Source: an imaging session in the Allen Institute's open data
# Brake and glance: parvalbumin cells in four visual areas of a running mouse

This mouse ran about a kilometre in 69 minutes, but seldom smoothly. Every few seconds it braked, often flicked its eye backward, and set off again. Inhibitory cells in its higher visual areas became more active at these brief interruptions, even in front of a black screen, and quieter during both fast, steady running and real rest. The same cell type in primary visual cortex (V1) depended more on the screen, and in an unexpected way. Bright moving dots on a dark background raised its activity by 60 to 80%, while a block of large drifting gratings, the textbook stimulus for V1, left it less active than a blank screen did.

## The cells and the experiment

Parvalbumin (PV) cells are fast-firing inhibitory neurons that make synapses on and near the cell bodies of pyramidal neurons. Other work has shown that they collect excitation from many neighbours and from incoming pathways, and return inhibition within milliseconds. Their activity therefore reflects both how hard a patch of cortex is driven and how firmly its output is restrained.

In this Allen Institute OpenScope session, PV cells of a five-month-old male expressed the slow calcium indicator GCaMP6s. They were imaged about nine times a second, at two depths per area, between 153 and 297 µm. Counting only once the cells that showed in both planes, there were 124: 23 in V1, 34 in the anteromedial area (AM), 40 in the anterolateral area (AL) and 27 in the rostrolateral area (RL). Activity is given in points, one point being 1% of a cell's mean fluorescence over the session.

The head-fixed mouse had no task and ran 91% of the time. It first saw twelve minutes of small grating patches that mapped receptive fields, then two minutes each of large gratings, a grey screen and a black screen. Fifty minutes of moving dots followed, in 2,024 trials. Large gratings and dots lasted one second, with half-second gaps. The dots filled a small central patch, a wide field, or both with different directions. Their coherence, the share of dots moving together, was 0, 60 or 100%.

Of the 124 cells, 109 had a measurable receptive field, and 117 responded more to a wide dot field than to the patch alone, with a rise beginning within about a tenth of a second. The V1 cells looked almost straight at the central patch. The AM cells looked about 23° below it, the AL cells 35° above it, and the RL cells well forward and below. Differences between areas are thus also differences between parts of the visual field.

## A brake and a glance recruit nearly every PV cell

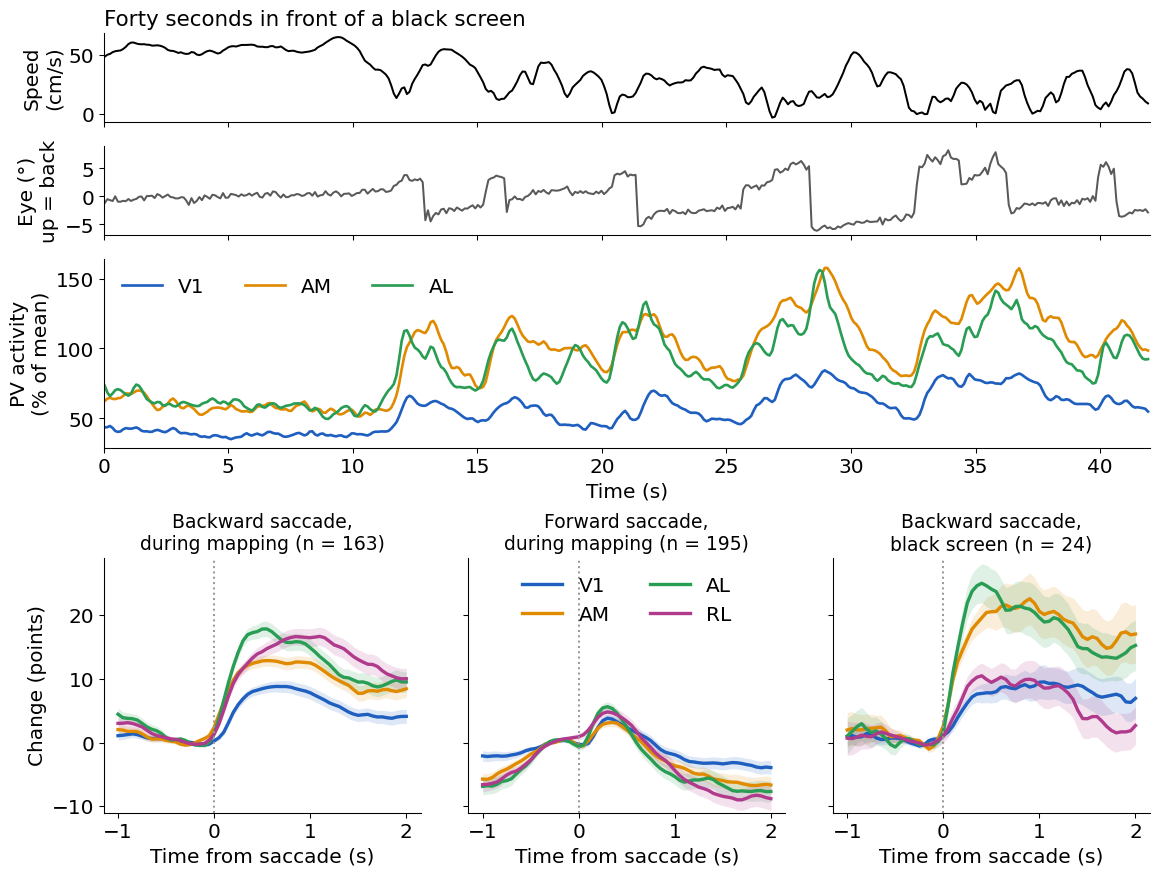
The mouse made about 2,000 saccades, quick eye movements of roughly 8°. During mapping they formed a regular sequence with its running. Speed fell on average from 26 to 10 cm/s, and near the slowest moment the eye jumped backward, toward the ear. In 88% of cases the next saccade brought it forward again, typically 0.8 s later, as the mouse sped up.

These backward saccades were followed by an average rise of 16 points in AL, 13 in RL, 12 in AM and 7 in V1. For comparison, a whole field of moving dots added about 25 points over the patch alone. The rise exceeded chance in 113 of the 124 cells, and no cell showed a reliable fall. It reached half height in 0.14 to 0.2 s.

Direction mattered, even allowing for running speed. Across the session, with responses to the dots discounted, isolated backward saccades raised the higher areas by about 7 points and forward saccades of the same size by 3. About half of the cells reliably favoured backward saccades, and a sixth favoured forward ones.

An image sweeping over the retina is an unlikely explanation, because the response persisted on blank screens. The 24 backward saccades on the black screen raised AL by 23 points and AM by 19, though those on grey gave only about 9. Largely the same cells responded strongly during mapping and on black (correlation 0.62 across the higher areas). A shift of focus is also unlikely, since it should brighten some cells and dim others, whereas this signal had one sign and outlasted the saccade by more than a second. The surrounding mesh of PV fibres brightened too, but the cell bodies kept three-quarters of their response when that background was fully subtracted.

The eye movement alone was not the whole cause. Braking without any saccade raised the higher areas by only 2.8 points, against 8.5 with a backward saccade. Yet saccades made at speed were weaker too, especially during the dots. There, backward saccades above 20 cm/s raised AM and AL by 2 to 3 points, against 8 to 9 near a standstill. V1 did the reverse, with 4.6 points at speed and 0.5 near a standstill, probably because braking itself lowered V1 during the dots.

During mapping, running and eye movements together predicted about 35 to 40% of the fluctuation in each higher area's mean activity, against 19% in V1. In the higher areas running alone predicted about 30%, and pupil size added almost nothing. During the dots the stimulus counted for more, and eye movements added only 1 to 4% to what everything else predicted.

Other work offers a possible route. Saccades send V1 a direction-specific, non-visual signal from the pulvinar nucleus of the thalamus, and fast-spiking cells in V1 distinguish saccade directions (Miura and Scanziani, 2022). In head-fixed mice, saccades also accompany attempts to turn the head (Zahler and colleagues, 2021). My guess is that AM and AL receive a signal about the whole act of orienting toward the side of space they represent. The resulting inhibition could restrain pyramidal cells just as a new view arrives. Head, neck and whisker movements were not measured here, and any of them could contribute.

## Fast running pulls V1 and the higher areas apart

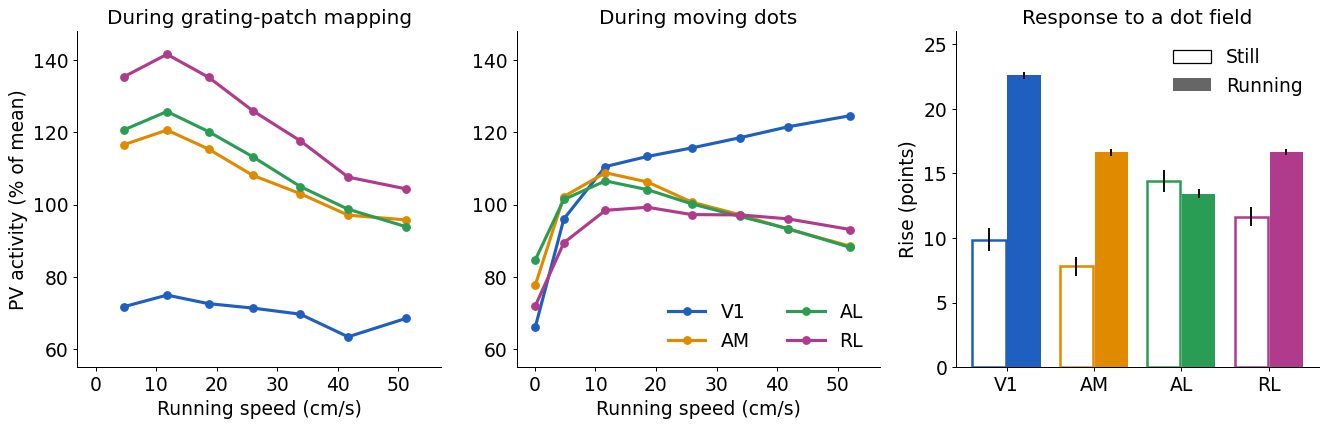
During the dots, PV cells in all four areas were least active when the mouse stood still. Unlike a brief brake, a halt of several seconds lowered every area, by 20 to 30 points. Slow running, at 8 to 20 cm/s, raised V1 by 43 points over rest and the other areas by 18 to 27. Beyond that speed the areas diverged. Above 40 cm/s, V1 gained another 11 points, while AM lost 17, AL 15 and RL only about 4. Of the 74 cells in AM and AL, 62 declined reliably, whereas 15 of the 23 V1 cells increased. The decline was not merely a shortage of glances, for it remained more than three seconds after any backward saccade.

V1's liking for speed depended on the stimulus. During mapping, fast running lowered V1 by 6 points and the higher areas by 23 to 32. On the blank screens it lowered all four, though that estimate rests on few sprints.

Running also enlarged the rise at each dot field, from 10 to 23 points in V1, from 8 to 17 in AM and from 12 to 17 in RL. AL was the exception, with 14 points at rest and 13 while running. Such rises start from the previous trial's fading tail, and measured against the patch alone V1's gain was about 1.5-fold. Only 120 wide-field trials caught the mouse still, and its pupil was smaller then, so rest and low arousal cannot be separated.

Running is known to raise PV activity in V1 (Pakan and colleagues, 2016). This mouse shows that a simple division into running and resting can hide a reversal in the higher areas. A plausible reading is that two inputs are at work. One amplifies visual drive during locomotion and dominates V1. The other accompanies slow, interrupted movement, fades in a straight sprint, and dominates AM and AL.

## Gratings turn V1's PV cells down, and dots turn them up

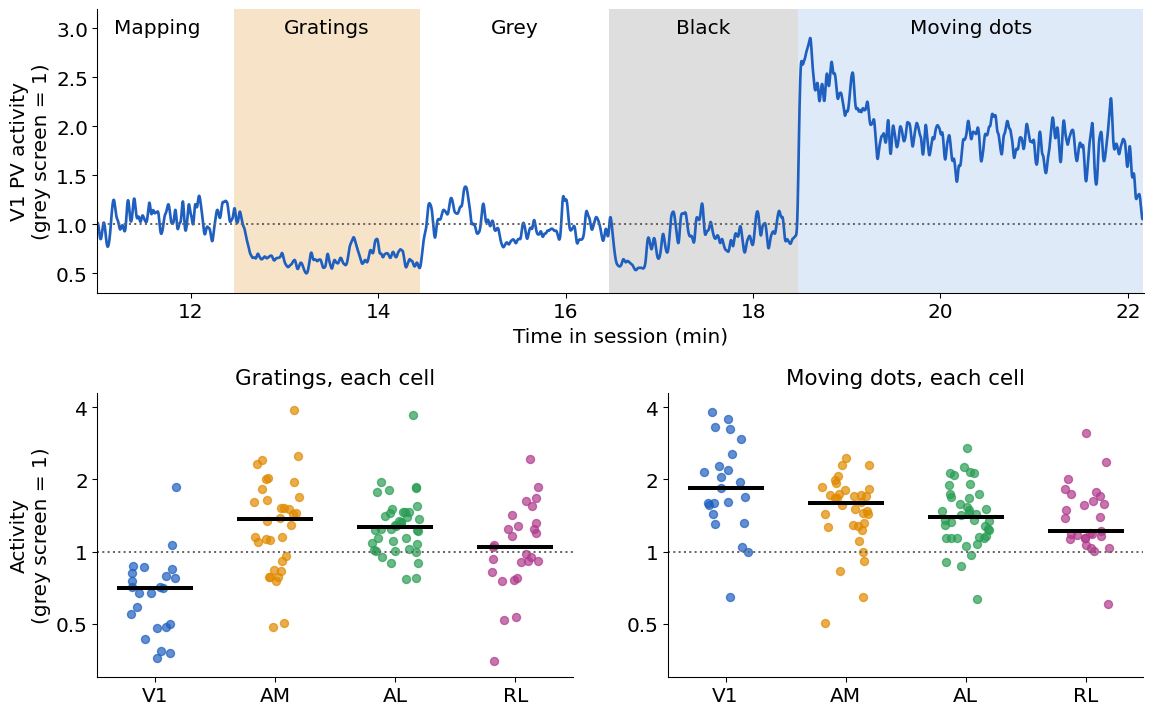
When the large, high-contrast gratings began, PV activity in V1 sank with a time constant of roughly 6 to 8 s, blurred by a simultaneous sprint. It settled at 65% of its level on the grey screen, and 21 of the 23 cells were lower. It stayed down for the two minutes and recovered within five seconds of the last grating. The drop was the same at both depths and at matched running speeds, and the surrounding fibres dimmed as well. Each grating lifted V1 by only a point or two, so the main effect was this slow, sustained fall.

The higher areas did not drop below their grey-screen level. RL was about unchanged, and AM and AL were nearly 30% more active, although they were about as active on the black screen.

In the early minutes of the dots, the V1 cells held at 1.8 times their grey-screen level, or 2.7 times their grating level. Over all fifty minutes they averaged 1.6 times grey. Every one of the 23 was more active under dots than under gratings. The dots differed in more than pattern, however. They appeared on a dark background, and each field brightened the screen enough to narrow the pupil by about a fifth.

One candidate mechanism for the fall involves another inhibitory class, the somatostatin cells. These sum activity over wide stretches of V1 and suppress pyramidal cells when a grating is large (reviewed by Barker and Baier, 2013). They also inhibit PV cells, a pathway implicated in contrast adaptation over seconds, although in that study PV activity mostly grew during high contrast (Heintz and colleagues, 2022). A large uniform grating could both remove the PV cells' local excitation and inhibit them directly. This remains a guess, as somatostatin cells were not imaged and the gratings came in a single block.

## Perfectly uniform motion is a weaker stimulus, except in AM

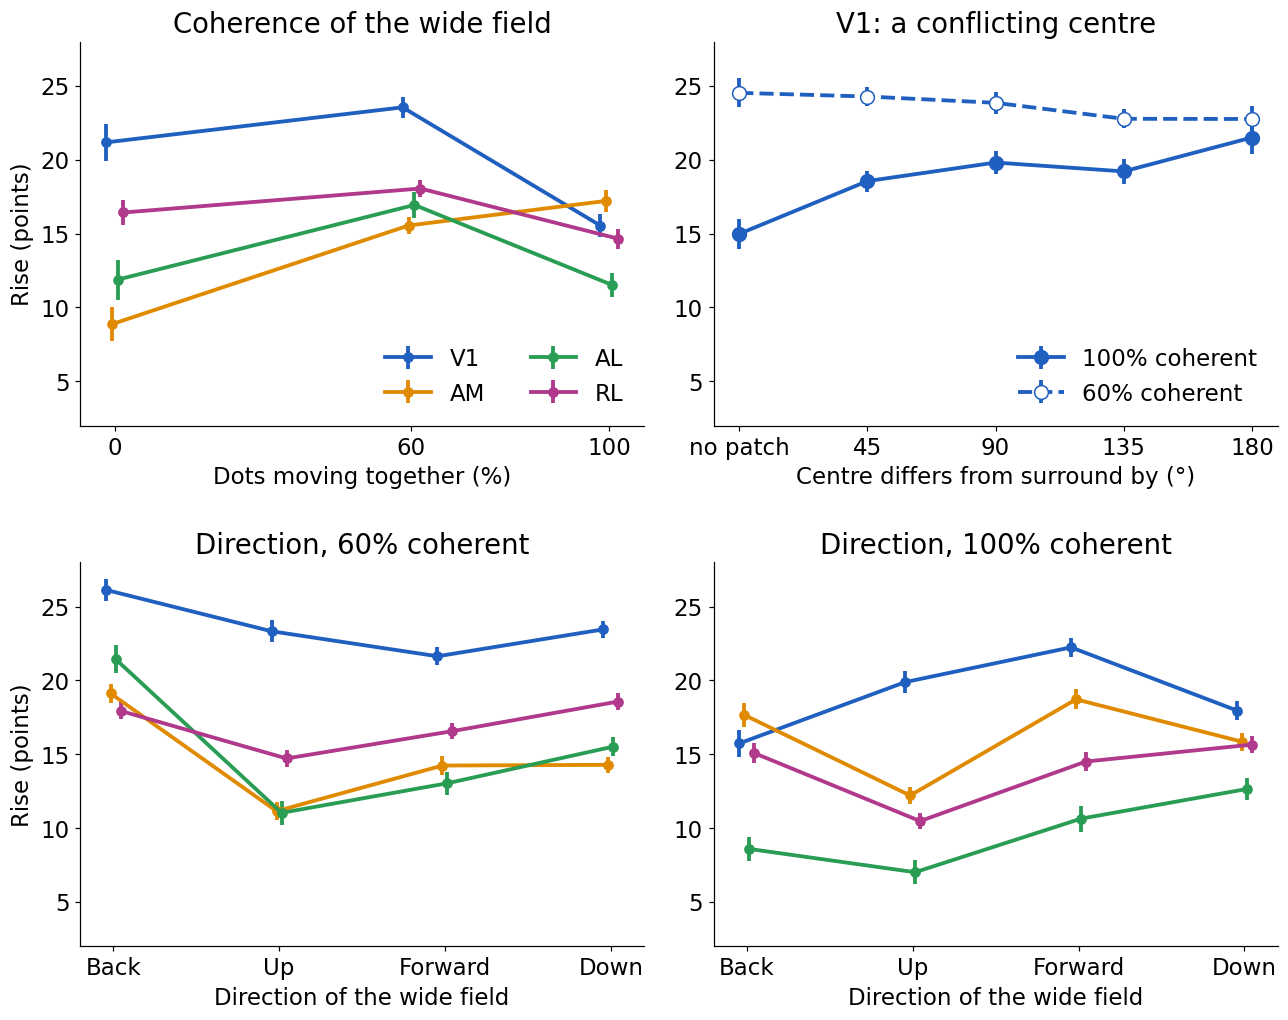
The dots allow a fairer test of uniformity, because coherence changed from trial to trial while the number of dots stayed the same. With running and eye movements taken into account, a field in which all dots moved together raised V1 by 16 points. A field with only 60% moving together raised it by 24. AL showed a similar drop, from 17 to 12, and RL a smaller one, from 18 to 15. Across these three areas, 53 of 90 cells reliably preferred the less coherent dots and 14 preferred full coherence. The difference held in both halves of the session and in trials without saccades. In V1 and AL it was largest for backward motion and small or absent for forward motion.

When the central patch moved in a different direction from a fully coherent surround, V1's response rose by about 4 points. Twenty of the 23 cells shifted that way, ten of them reliably, though the patch's border may account for some of the gain. At 60% coherence, where the field was already mixed, a conflicting centre added nothing. It added little in the higher areas, whose receptive fields were centred away from the patch.

These results fit a cell that pools many direction-tuned neighbours. Mixed motion would engage several groups of them, and uniform motion only one, itself restrained by its matching surround. Two observations do not fit so simply. Wholly incoherent dots gave V1 21 points and AL 12, less than the 60% mixture. And a conflicting centre helped with only three of the four surround directions, failing when the surround moved backward.

AM alone lost nothing at full coherence, giving 9, 16 and 17 points at 0, 60 and 100%. Nineteen of its 34 cells reliably preferred full coherence to none, and one preferred the reverse. This agrees with Sit and Goard (2020), who found AM the most responsive of the mouse's visual areas to coherent motion. They also found stronger responses in the lower visual field, which these AM cells faced. The PV cells probably inherit the preference from the circuit around them. Yet AL, RL and V1 also gained from coherence in that study, whereas here they responded no more to full coherence than to none.

## Direction preferences are shallow and shift with coherence

Most cells, 104 of 124, responded differently to the four main directions of the wide field. A typical cell's best and worst directions lay only 8 points apart, a third of what the field added over the patch alone. Together, however, the cells identified the direction on 79% of held-out trials, where chance is 25%. On trials without saccades they still reached 73%.

In the higher areas, upward motion was the weakest direction at both coherences. Of 87 tuned cells, only seven preferred it, while 45 preferred backward motion, the direction in which scenery passes a running mouse. That backward bias came mainly from the 60% dots, where about 70% of tuned cells shared it. At full coherence about 40% did, and backward motion was no longer the strongest direction in any area. Saccades are an unlikely source of the bias. The eye tended to drift with the dots and jump back, so the potent backward saccades were commonest during forward motion, on 56% of trials against 18%.

V1's preference reversed outright. Backward motion beat forward motion at 60% coherence, by 26 points to 22, and lost at full coherence, by 16 to 22. The reversal appeared in both halves of the session, and its cause is unknown. V1 also followed the small patch. Nineteen of its 23 cells distinguished the patch's direction within a moving surround, against 2 of the 101 cells elsewhere. This is what local pooling would predict, if each PV cell takes on a diluted version of its neighbours' preferences.

## Little memory of the last trial, but adaptation over tens of seconds

Repeating a direction on consecutive trials did not weaken the response. The change was within one point of zero in AM, AL and RL, and V1 responded slightly more, by 2.0 ± 0.6 points. After a trial with only the small patch, the next wide field produced a larger rise in V1, 29 points instead of 21. But that rise began 18 points lower and ended 10 lower, a pattern that the slow decay of the calcium signal could produce by itself.

Slower adaptation was clear. The first dots after the black screen drove V1 to 183% of its session mean, against 138% one to three minutes later. The excess faded with a time constant of 20 to 45 s in V1, 15 to 30 s in AM, 10 to 20 s in RL and about 10 s in AL. These are rough figures from a single transition, during which the mouse also sped up. Readjustment of the retina to light probably contributes, and the novelty of the dots may as well.

Between the early and the last ten minutes of dots, the rise at each field shrank by about a third in RL and by 10 to 15% elsewhere. Overall brightness fell about as much, while a few cells doubled. Slow drift of the focal plane or bleaching could produce this, so the session does not establish habituation over the hour.

## Three cells that broke the pattern

One deep V1 cell fell to 48% of its grey-screen level under gratings and, unlike its neighbours, to 65% in the first ten minutes of dots. It then brightened steadily, perhaps through drift, and ended above its grey level. It also had the largest saccade response in V1, 21 points. Another V1 cell at the same depth was the only one clearly excited through the grating block, reaching 1.9 times its grey level.

In RL, one cell was far more selective than any other. It rose by 55 points for forward motion and 15 for backward motion, a spread five times the typical one, and produced occasional transients up to six times its mean brightness. Its outline was a narrow crescent, so it may be a thick dendrite rather than a cell body.

## What this session adds

In one mouse, with one site per area, the same inhibitory cell type reported different things in neighbouring parts of cortex. In V1 it mainly followed the screen, favouring mixed over uniform motion and falling under large gratings, and running amplified its response to dots. In the higher areas it marked more strongly the moments when the animal slowed and looked aside. Whether that surge of PV activity quiets the local pyramidal cells, or only keeps pace with their own excitation, will take a recording of both.

